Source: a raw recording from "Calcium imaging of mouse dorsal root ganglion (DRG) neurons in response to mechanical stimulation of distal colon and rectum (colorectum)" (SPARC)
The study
The authors removed mouse colorectum with its spinal nerves and DRGs (T12 to S1) attached, kept them in 32-34 °C Krebs solution, and imaged sensory neurons while stimulating the colorectum mechanically (distension, mucosal shear) and then chemically. The collection was made to characterise the chemosensitivity of colorectal sensory neurons and map where they lie in the ganglia.

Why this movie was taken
It is one recording of many, not chosen for what it shows, from a T12 ganglion of mouse 20200826 (zymosan group). Going by the file name, the stimulus is probably graded colorectal distension (15 to 60 mmHg); onset times are not recorded. VGLUT2 sensory neurons express GCaMP6f (brighter when calcium rises); only a small share of a ganglion's neurons serve the colon. Left: widefield fluorescence, reduced in size. Right: the same field aligned, showing each spot's rise over baseline relative to its surroundings (black none, white 7%), lightly smoothed; it hides field-wide changes, and focus shifts, movement, debris or dust can light it up. 175 frames, one in 7 of 1225, so brief events can be missed. No time stamps; complete recordings of the series last about 30-35 s. Scale not recorded.

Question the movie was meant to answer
Do any neurons in this ganglion change their calcium signal during the recording, and if so where and when?

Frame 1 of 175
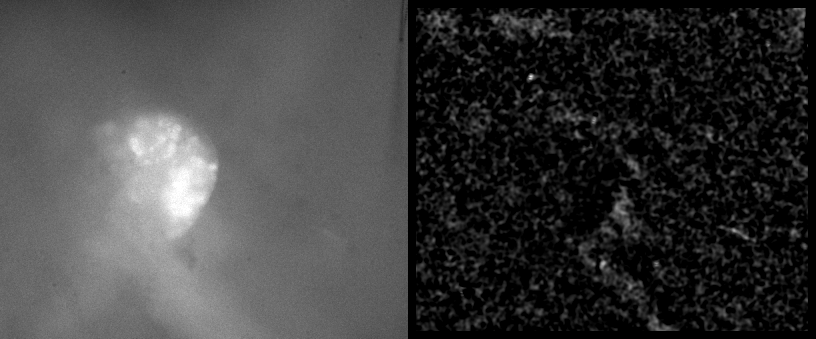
This T12 dorsal root ganglion houses the cell bodies of sensory neurons, whose axons run one way toward peripheral targets, including the colorectum, and the other toward the spinal cord. When the gut wall stretches, mechanically gated channels in the colonic endings depolarise them. If spikes follow, they travel along the axon and can invade the soma, where voltage-gated channels admit calcium and GCaMP6f brightens within a fraction of a second, then fades over a second or so. Graded distension, the probable stimulus here, would ask which few somata receive colonic input and at what pressure they fire.

The VGLUT2 neurons are packed in the bright, rounded ganglion, where small round profiles suggest individual somata in two dense clusters; the paler bands leaving its lower end are probably nerve or root. Their resting brightness reflects GCaMP6f expression, basal calcium, autofluorescence and packing together, so the brightest cells need not be active.

No soma stands out as firing yet. The change map shows only weak, irregular patches along the ganglion's lower flank and the adjoining nerve, more like slight tissue movement than a cell-shaped calcium rise, and the thin streak outside the ganglion is probably a fibre or debris. I read this as a resting ganglion.

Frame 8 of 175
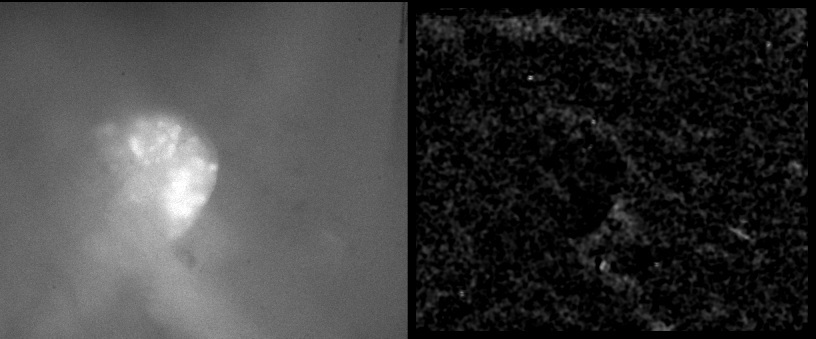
The ganglion stays quiet, and its tissue begins to shift only in the last sample: no soma shows a calcium rise in the sampled frames, about 1.3 s if this recording has the usual length. The two clusters of neurons keep the same bright and dim cells, and the change map stays dark over most of the ganglion, with no round, cell-sized spot appearing and fading.

The patches along the lower flank and nerve hold almost the same irregular outline while the ganglion is still, then weaken in the last sample, just as the field's edge starts to move in around the aligned tissue. A brief burst of spikes would probably make a soma brighten quickly and decay over this time, so a fixed pattern along tissue borders that changes when the tissue moves fits displacement better than firing. The streak outside the ganglion stays put, as a fibre or debris would.

Filling of the colon could start such a shift, but so could bath flow or handling. A single spike may raise too little calcium to see, or fall between sampled frames, so silence here does not rule out sparse activity.

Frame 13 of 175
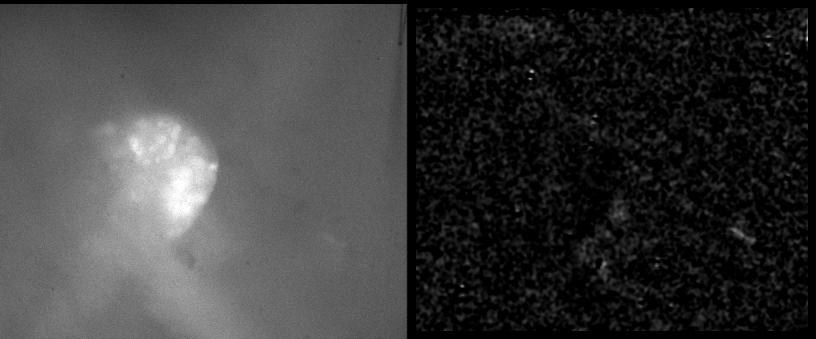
The ganglion's neurons remain silent while the tissue is carried away from the position it held at the start. Over roughly another second, if the recording has the usual length, the field's edge moves further in and then nearly levels off, so the ganglion has been displaced by a fraction of its own width and is being held there. No soma in either neuron cluster brightens, and the change map stays dark over the packed cell bodies.

The glow along the lower flank fades to a faint, diffuse patch just outside the ganglion's bright edge as the tissue moves. A slow calcium decay could fade too, but this patch lies beside the visible somata, has no sharp cell outline and changes with position. Tiny specks have also split into bright pairs, as dust fixed to the optics would when the tissue beneath it moves.

The glow at the start therefore marked the undisplaced tissue, and its loss is a movement, not neurons falling quiet. A first filling of the colon could push or pull the ganglion in this way through its attached nerve, but bath flow or handling could do the same, and no soma fires with it.

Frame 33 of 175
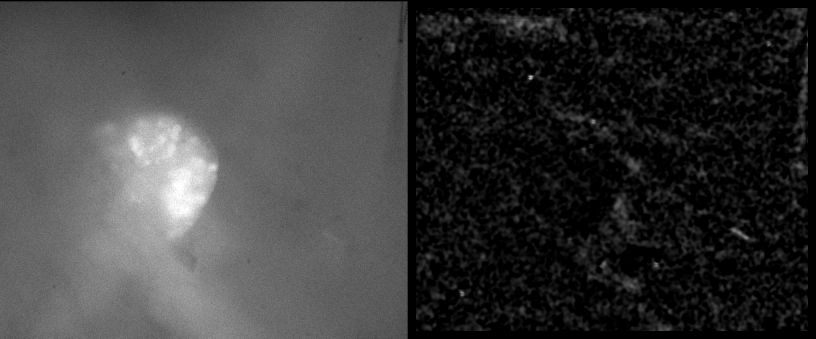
The ganglion holds its displaced position for most of this stretch and then swings back to where it began, with no detectable firing. The stretch lasts about 3.5 s if the recording has the usual length. While the tissue is held, the flank glow stays sunk into the background and no soma in either cluster brightens. A colonic afferent that keeps firing through a maintained stretch should have held its soma bright over this time.

In the last two samples the field's edge retreats, and weak patches reappear together along the ganglion's upper margin, just outside the small bright profile at its outer edge, along the lower flank and at the nerve border. They repeat the pattern seen at the start, so they mark the return of the tissue to its first position. Firing neurons would light up as separate round somata inside the clusters, which remain dark.

The displacement therefore lasted about 4.5 s and reversed within a few tenths of a second. A distension step being applied and released would have that shape. Bath flow or handling could also move the ganglion, and nothing in the neurons themselves dates the stimulus.

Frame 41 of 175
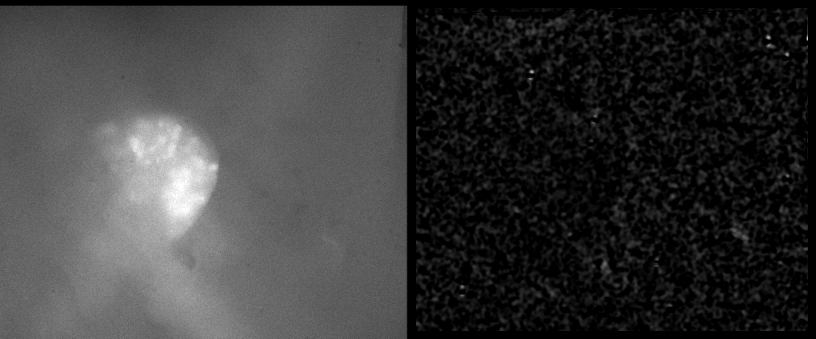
The ganglion rests near its first position and is then displaced a second time, still without a detectable calcium response. The stretch lasts roughly 1.5 s if the recording has the usual length. The patches along its margins, the lower flank and the nerve border hold their outlines while it is at rest, then fade and nearly vanish together in the last two samples. Calcium cleared by separate neurons would fall at each cell's own pace, and would not take patches outside the ganglion with it, so this supports the displacement reading.

In the current frame the field's edge has moved in again, slightly further than in the earlier displacement, and tiny specks in the change map have split into pairs, as dust fixed to the optics would once alignment follows moving tissue. The somata keep their contrast, so defocus does not obviously hide a response.

A second shift after a short rest is what repeated distension steps would produce, though pulsed bath flow or handling remains possible. Any colonic neurons in view have not answered this onset with a visible rise.

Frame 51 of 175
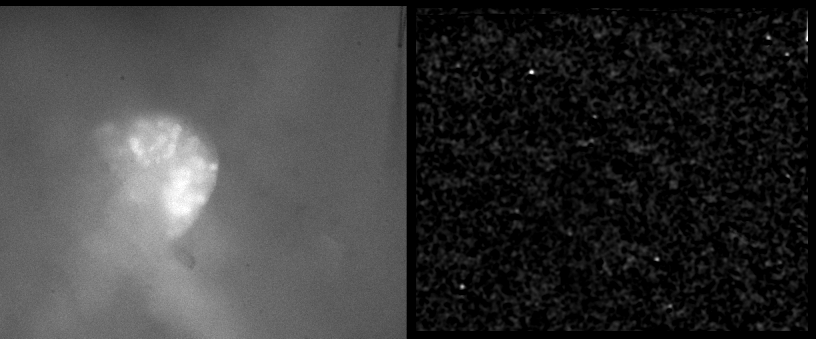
The ganglion stays quiet while its tissue is held in the displaced position for a second time. Over about 2 s, if the recording has the usual length, no soma in either cluster shows a clear calcium rise. The field's edge moves slightly further in at first and stays there, and bright specks in the change map hold steady where dark dust lies outside the ganglion.

Two similar specks lie over the upper part of the ganglion. One was already there before the jump and the other has strengthened with it; both are smaller than the somata and have dark partners, so they are probably dust too. A burst-driven calcium rise should decay over this time, and these barely fade.

A diffuse patch just outside the ganglion's outer margin appears midway and weakens by the end, together with faint glows below the flank and at the distant streak, which suits slight movement better than firing. The abrupt jump, the hold and the earlier return argue against slow drift. A distended colon keeping its load on the attached tissue would fit, but the neurons give no independent sign of it.

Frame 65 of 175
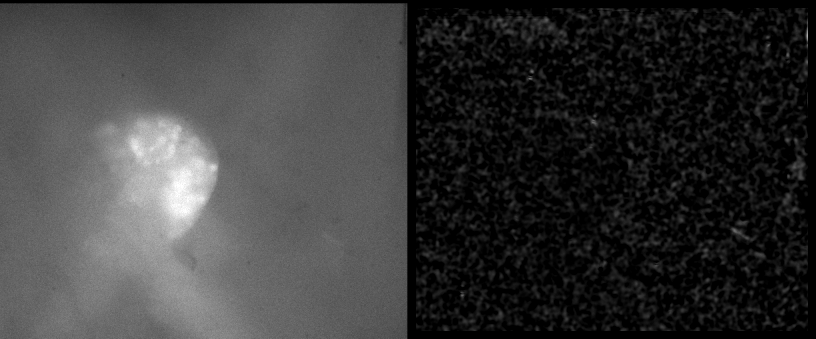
The ganglion's neurons still show no calcium response, and the tissue starts swinging back toward its first position, ending the second displacement. For most of this stretch, about 2.5 s if the recording has the usual length, the displaced state holds and no soma brightens. By the last sampled frame the field's edge has retreated, and the bright specks have collapsed into faint, striped fragments. The two over the ganglion's upper part change together with those outside it, which strongly supports dust over firing cells.

The diffuse patch just beyond the outer margin flickers, is clearest just before this shift, and then vanishes with it. A calcium rise could also end between samples, but the patch's position outside the ganglion and its shared timing favour movement. The distant streak persists on its own, probably a fibre or debris changing position or focus.

This hold lasted about 4.5 s, the same as the first. Two equal holds with abrupt starts and ends look more like a timed stimulus than spontaneous contraction, and colonic pressure being released would end them this way. No soma brightens or dims with the release.

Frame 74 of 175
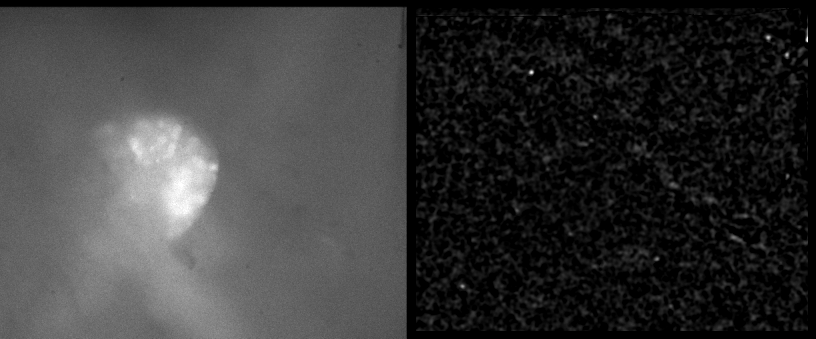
The ganglion's neurons remain without a detectable calcium response while the tissue rests near its first position and is then displaced a third time, all within about 1.7 s if the recording has the usual length. First the field's edge retreats, and the weak patches seen at the start and in the earlier rest reappear together along the upper margin, just outside the small outer profile, along the lower flank and at the nerve border. They hold their outlines, vanish between closely spaced samples, and by the current frame the edge has moved in again, further than in either earlier shift, and the dust specks are compact and bright.

This repeat strengthens the displacement reading: the same border pattern returns when the tissue returns to a similar position, whereas a firing neuron should brighten as a separate soma and decay at its own pace.

The shifts now recur at an even interval and grow each time. Graded distension would do that: a similar mouse preparation used 5-second steps of rising pressure (PMC6513768). So these are probably the pressure steps, transmitted mechanically to the ganglion, although this movie carries no pressure record. The somata keep their contrast, so a strong response is unlikely to be hidden by defocus.

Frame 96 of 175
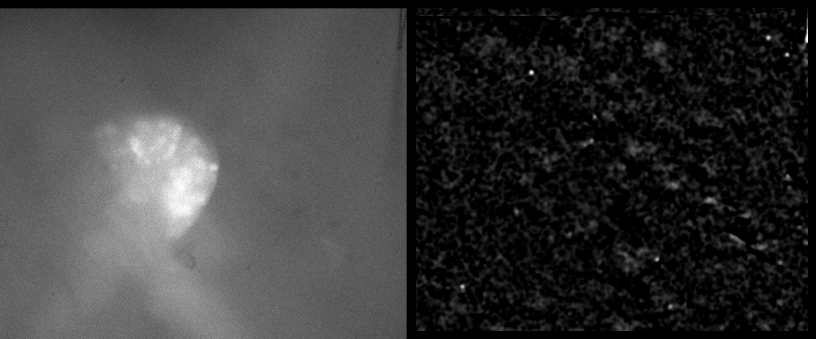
The ganglion's neurons remain without a detectable calcium response while the tissue holds its third and so far largest displacement for about 4 s, if the recording has the usual length. This pause is informative: afferents classed as low-threshold muscular respond at every distension level in lumbosacral ganglia (PMC6513768), and sustained firing would hold calcium up in separate somata. Here both clusters keep the same bright and dim cells.

Within the ganglion the change map shows the steady, probably dust specks and a few faint patches, including one below the upper cluster. These amount to a rise of only one or two per cent, come with the shift and stay level, and other places dim by similar amounts, as expected if cells sit slightly differently under the optics. Weak firing cannot be told from this.

Outside, patches in a loose row from the outer margin to the distant streak strengthen during the hold. Their elongated, diffuse shapes suggest connective tissue or fibres sliding or changing focus rather than cell bodies, though weak axonal calcium cannot be excluded. If the colon is distended now, as seems likely, its input to the visible somata is absent, weak or too sparse to detect.

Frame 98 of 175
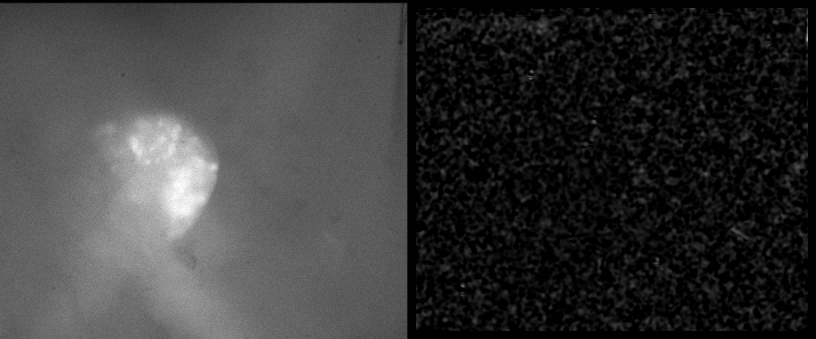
The ganglion's neurons still give no detectable calcium response, and the tissue swings most of the way back toward its first position, ending the third displacement within about 0.4 s if the recording has the usual length. The two tiny specks over the upper ganglion break into faint stripes in the same sample as those outside it, just as the field's edge retreats. This repeats the earlier return and again favours dust over firing cells, since separate neurons would clear calcium at their own pace.

The diffuse patches beyond the outer margin and the dust weaken over the same samples. Their shared timing ties the patches to the shift itself; fading axonal calcium is less likely, because unconnected patches across the field dim together with dust.

This hold, too, lasted about 4.5 s. Colonic pressure being released at the end of a step would produce this return and is now the likeliest cause, but with no soma brightening or dimming, the neurons themselves do not confirm it.

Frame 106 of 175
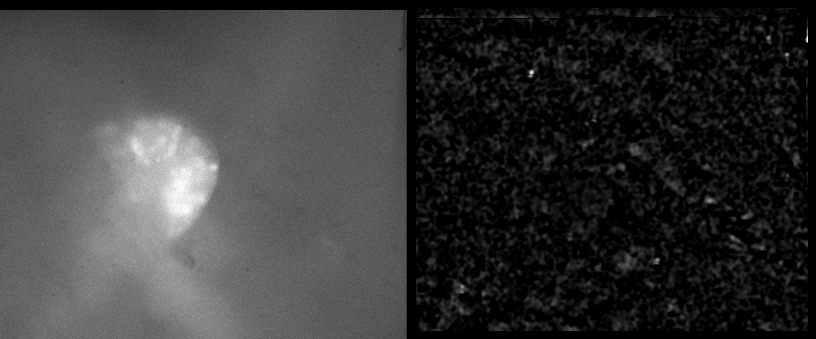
The ganglion's neurons still show no convincing calcium response, while the tissue rests close to its first position and is then displaced a fourth time, further than before, over about 1.5 s if the recording has the usual length. During the rest, weak patches appear beyond the outer margin, near the nerve, along the distant streak and at the field's far edge. They hold their outlines for several samples and fade just before the field's edge moves well in. A different set of patches then appears in a loose row outside the ganglion, the same row as in the last displacement, so these probably reflect surrounding tissue sliding or changing focus.

A weak spot at the small bright profile on the ganglion's edge brightens with the shift. It did so more faintly in the last displacement and dimmed with the return, so the profile's position, not a soma starting to fire, is the likelier cause. One tiny speck over the upper ganglion weakens as a speck outside brightens, which fits dust crossing differently lit tissue.

Four evenly spaced shifts of growing size fit a graded series of distension steps better than stray bath flow or handling. The new step brings no visible neuronal answer yet.

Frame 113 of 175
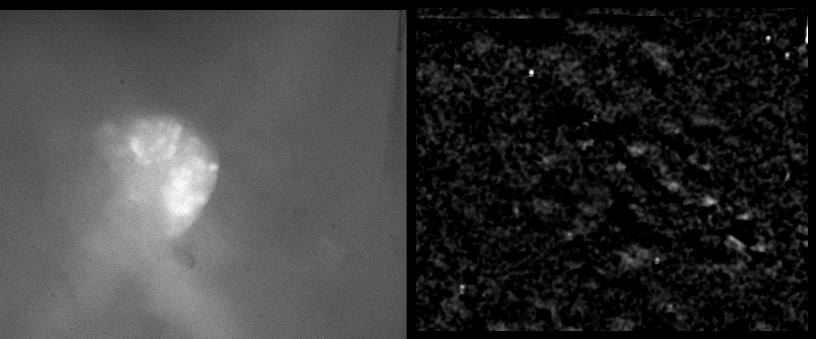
The ganglion's neurons still give no convincing calcium response, and the tissue holds its fourth and largest displacement for about 1.4 s, if the recording has the usual length. The loose row of patches running from just beyond the outer margin to the distant streak sharpens within one sample, then keeps nearly the same outline and strength. It is the row seen in the previous displacement, now stronger. A burst in axons would probably not brighten so many separate patches in one step and then hold them level, so a sheet or strand of connective tissue shifted out of its baseline position or focus fits better, although steady axonal firing cannot be excluded.

The weak spot at the small bright profile on the ganglion's edge strengthens in the same step and persists with the row, and the faint patch below the upper cluster does the same. Both scale with the size of the shift, which weakens the idea of somata starting to fire. Both clusters keep the same bright and dim cells. This is probably the highest pressure so far, yet no strong sensory discharge is detectable here.

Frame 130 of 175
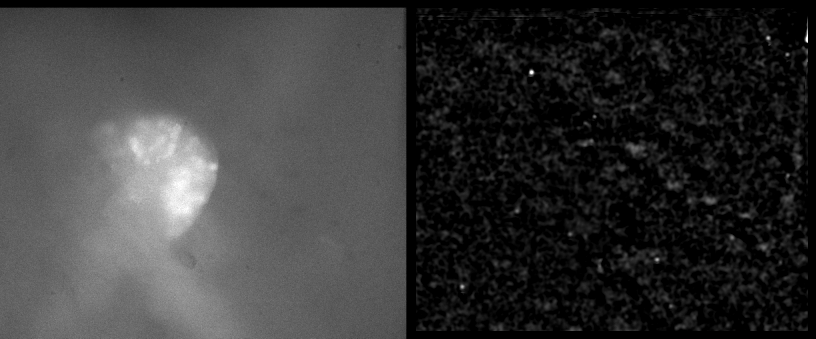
The ganglion's neurons still show no detectable calcium response. The tissue holds its fourth displacement for most of this stretch, about 3.3 s if the recording has the usual length, then starts to swing back. The row of patches beyond the outer margin keeps almost the same outline and strength until the last half-second or so, when it weakens as the field's edge begins to retreat.

The weak spot at the small bright profile on the ganglion's edge was as steady as the row and weakens with it, so it was very probably displacement, not a soma firing. Axons could all fall silent together if distension ended, but the matching shift makes connective tissue sliding back likelier.

The cell bodies keep the same contrast before and after the turn, and both clusters still show no separate soma brightening or decaying. This hold again lasted about 4.5 s, like the three before it, so release of a distension step is the likeliest cause. If the last step was the strongest pressure, neither its maintained stretch nor its end drew a visible response from these neurons.

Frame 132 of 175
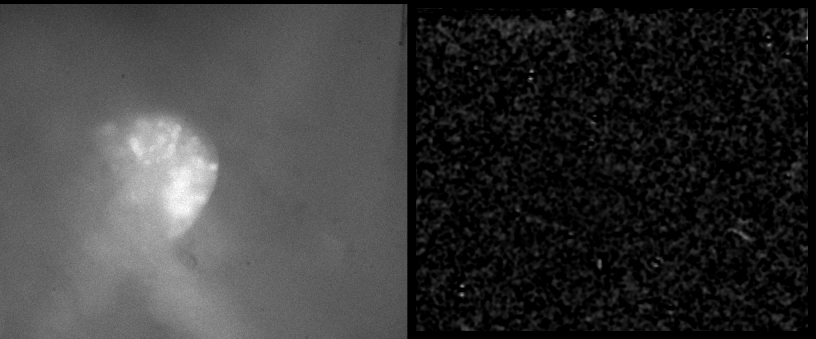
The ganglion's neurons still show no calcium response as the tissue continues the return that began in the last stretch, within about 0.4 s if the recording has the usual length. The row of patches beyond the outer margin thins to one faint remnant, then disappears, while the field's edge retreats further. The tiny specks over the upper ganglion split into weak pairs along with those outside it, as fixed dust would when the tissue beneath it moves, and unlike a soma clearing calcium.

The row fades in step with the tissue's position rather than on a decay of its own. The distant streak sharpens as the row vanishes. That opposite change fits a fibre or debris moving or changing focus better than axons falling silent together. Both clusters keep their bright and dim cells. The pressure is probably being released, and no soma shows the fading tail that a strong discharge during the step would leave.

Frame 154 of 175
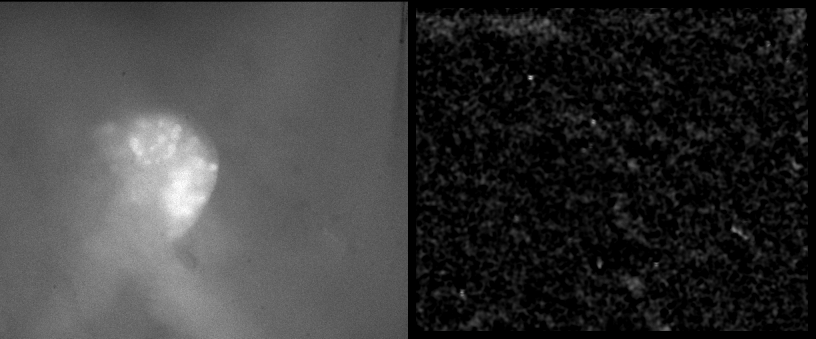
The ganglion's neurons still show no convincing calcium response over about 4.2 s, if the recording has the usual length. The tissue creeps the rest of the way back in the first second or two, to a position close to where it began, then stays nearly still. The specks over the upper ganglion become compact with those outside it, so compact specks do not always mean a displaced position.

As the tissue settles, faint patches appear at the far edges of the field and near the nerve border, as in the earlier rests. A weak spot remains beside the small bright profile at the ganglion's outer edge and flickers without a clear rise and decay. A weakly firing soma is possible, but similar patches beside it marked the earlier rests, so tissue position remains likelier.

Both clusters keep the same bright and dim cells while the tissue is steady. No fifth displacement arrives after an interval like the earlier ones, so the distension series has probably ended. Discharge that outlasts the stimulus should stand out now that movement is small, and none does.

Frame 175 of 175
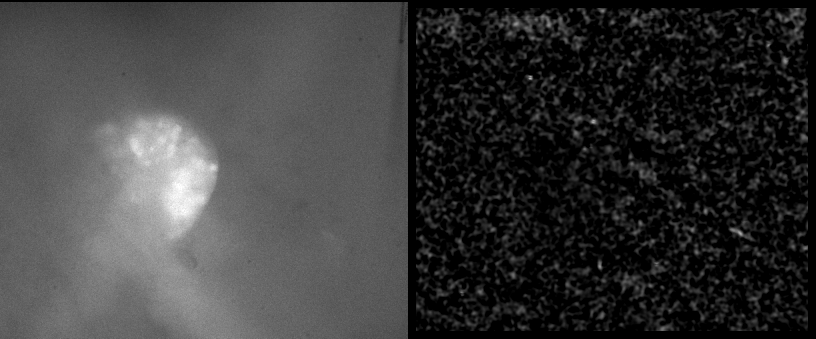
The ganglion ends the recording without a detectable calcium response in any visible soma, over a last stretch of about 4 s if the recording has the usual length. Both clusters keep the same bright and dim neurons, and the tissue is nearly still, so movement is unlikely to be hiding a strong discharge.

The weak spot beside the small outer profile keeps flickering. In several samples it runs into a faint diagonal strand leading away from the ganglion, which suits a fibre or connective tissue better than a firing soma. By the last sample the strand is lost in coarser grain across the whole map, which limits sensitivity there. The distant streak stays, as before.

So the sampled recording shows four growing, evenly timed displacements but no convincing neuronal activation. If they are the distension steps, the neurons in view were probably tested at every level and stayed quiet. That is not surprising: tracing in male mice found only a few scattered T12 neurons serving the distal colon, most lying in L6 (PMC11263295). Those in view may have no colonic input, a threshold that was not reached, or firing too sparse or deep to detect.

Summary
T12 sensory neurons carry signals from the periphery to the spinal cord. Stretch of the gut wall can make colonic endings spike, and if spikes reach the soma, calcium enters and GCaMP6f brightens. Here the ganglion's two clusters of VGLUT2 neurons kept the same bright and dim cells, and no soma showed a separable rise and decay.

The ganglion did move, four times. Assuming the usual 30-35 s, it was displaced at about 1.5-6 s (frames 8-31), 7.5-12 s (41-64), 14-18 s (74-97) and 20-24 s (106-129), swinging back most or all of the way each time. The shifts grew in the ratio 1 : 1.3 : 1.6 : 2.2. After the last, the tissue crept back by frame 141 and stayed near its first position. The same four shifts, at the same frames, occur in two other recordings of this mouse's T12 ganglion, so they follow the stimulus protocol. They are very probably the distension steps; a similar preparation used 5-second steps of 15, 30, 45 and 60 mmHg (PMC6513768). Patches along the margins, the nerve border and a row beyond the outer edge followed these movements.

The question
No visible neuron convincingly changed its calcium signal, during or after any step. Frames 20, 50, 96 and 113 sample the four displacements, and frames 36, 70 and 175 the rests. A spot at the ganglion's edge and a faint patch below the upper cluster brightened by a few per cent at most, more with each larger shift. They tracked position without delay and are not counted; nor are the tiny specks, which are dust, since they hold the same place in the other recordings.

The movie mostly answers. In an S1 recording of the series, several somata rose by about 4-10% over their surroundings during distension; rises like that would have stood out here. It cannot exclude changes of two or three per cent that coincide with movement, brief events between samples, deep cells, or a response shared across the ganglion, although the ganglion as a whole dimmed slightly, as its surroundings did, at each step.

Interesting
1. The displacements mark the stimulus: onsets 32-33 frames (about 6 s) apart, 24 frames long, growing each time. Timing and link to the protocol are fairly sure; whether the filling colon or the apparatus moves the tissue is a guess. A T12 shear recording from another mouse also shows repeated shifts, so movement alone does not identify distension. Test: record pressure and ganglion position together, with the colon detached as control.

2. The row beyond the outer margin and the patch below the upper cluster strengthened with the size of the shift. They may be tissue that carries load, or weak graded firing masked by movement. Moderately sure of movement, unsure of identity. Test: add a calcium-insensitive fluorophore, block spikes with tetrodotoxin, then stain axons and collagen.

3. Silence at every step fits sparse colonic input. Tracing in male mice found only a few scattered T12 neurons from the distal colon and most in L6 (PMC11263295). Moderately sure. Test: trace colonic neurons retrogradely and image those cells in three dimensions during distension.

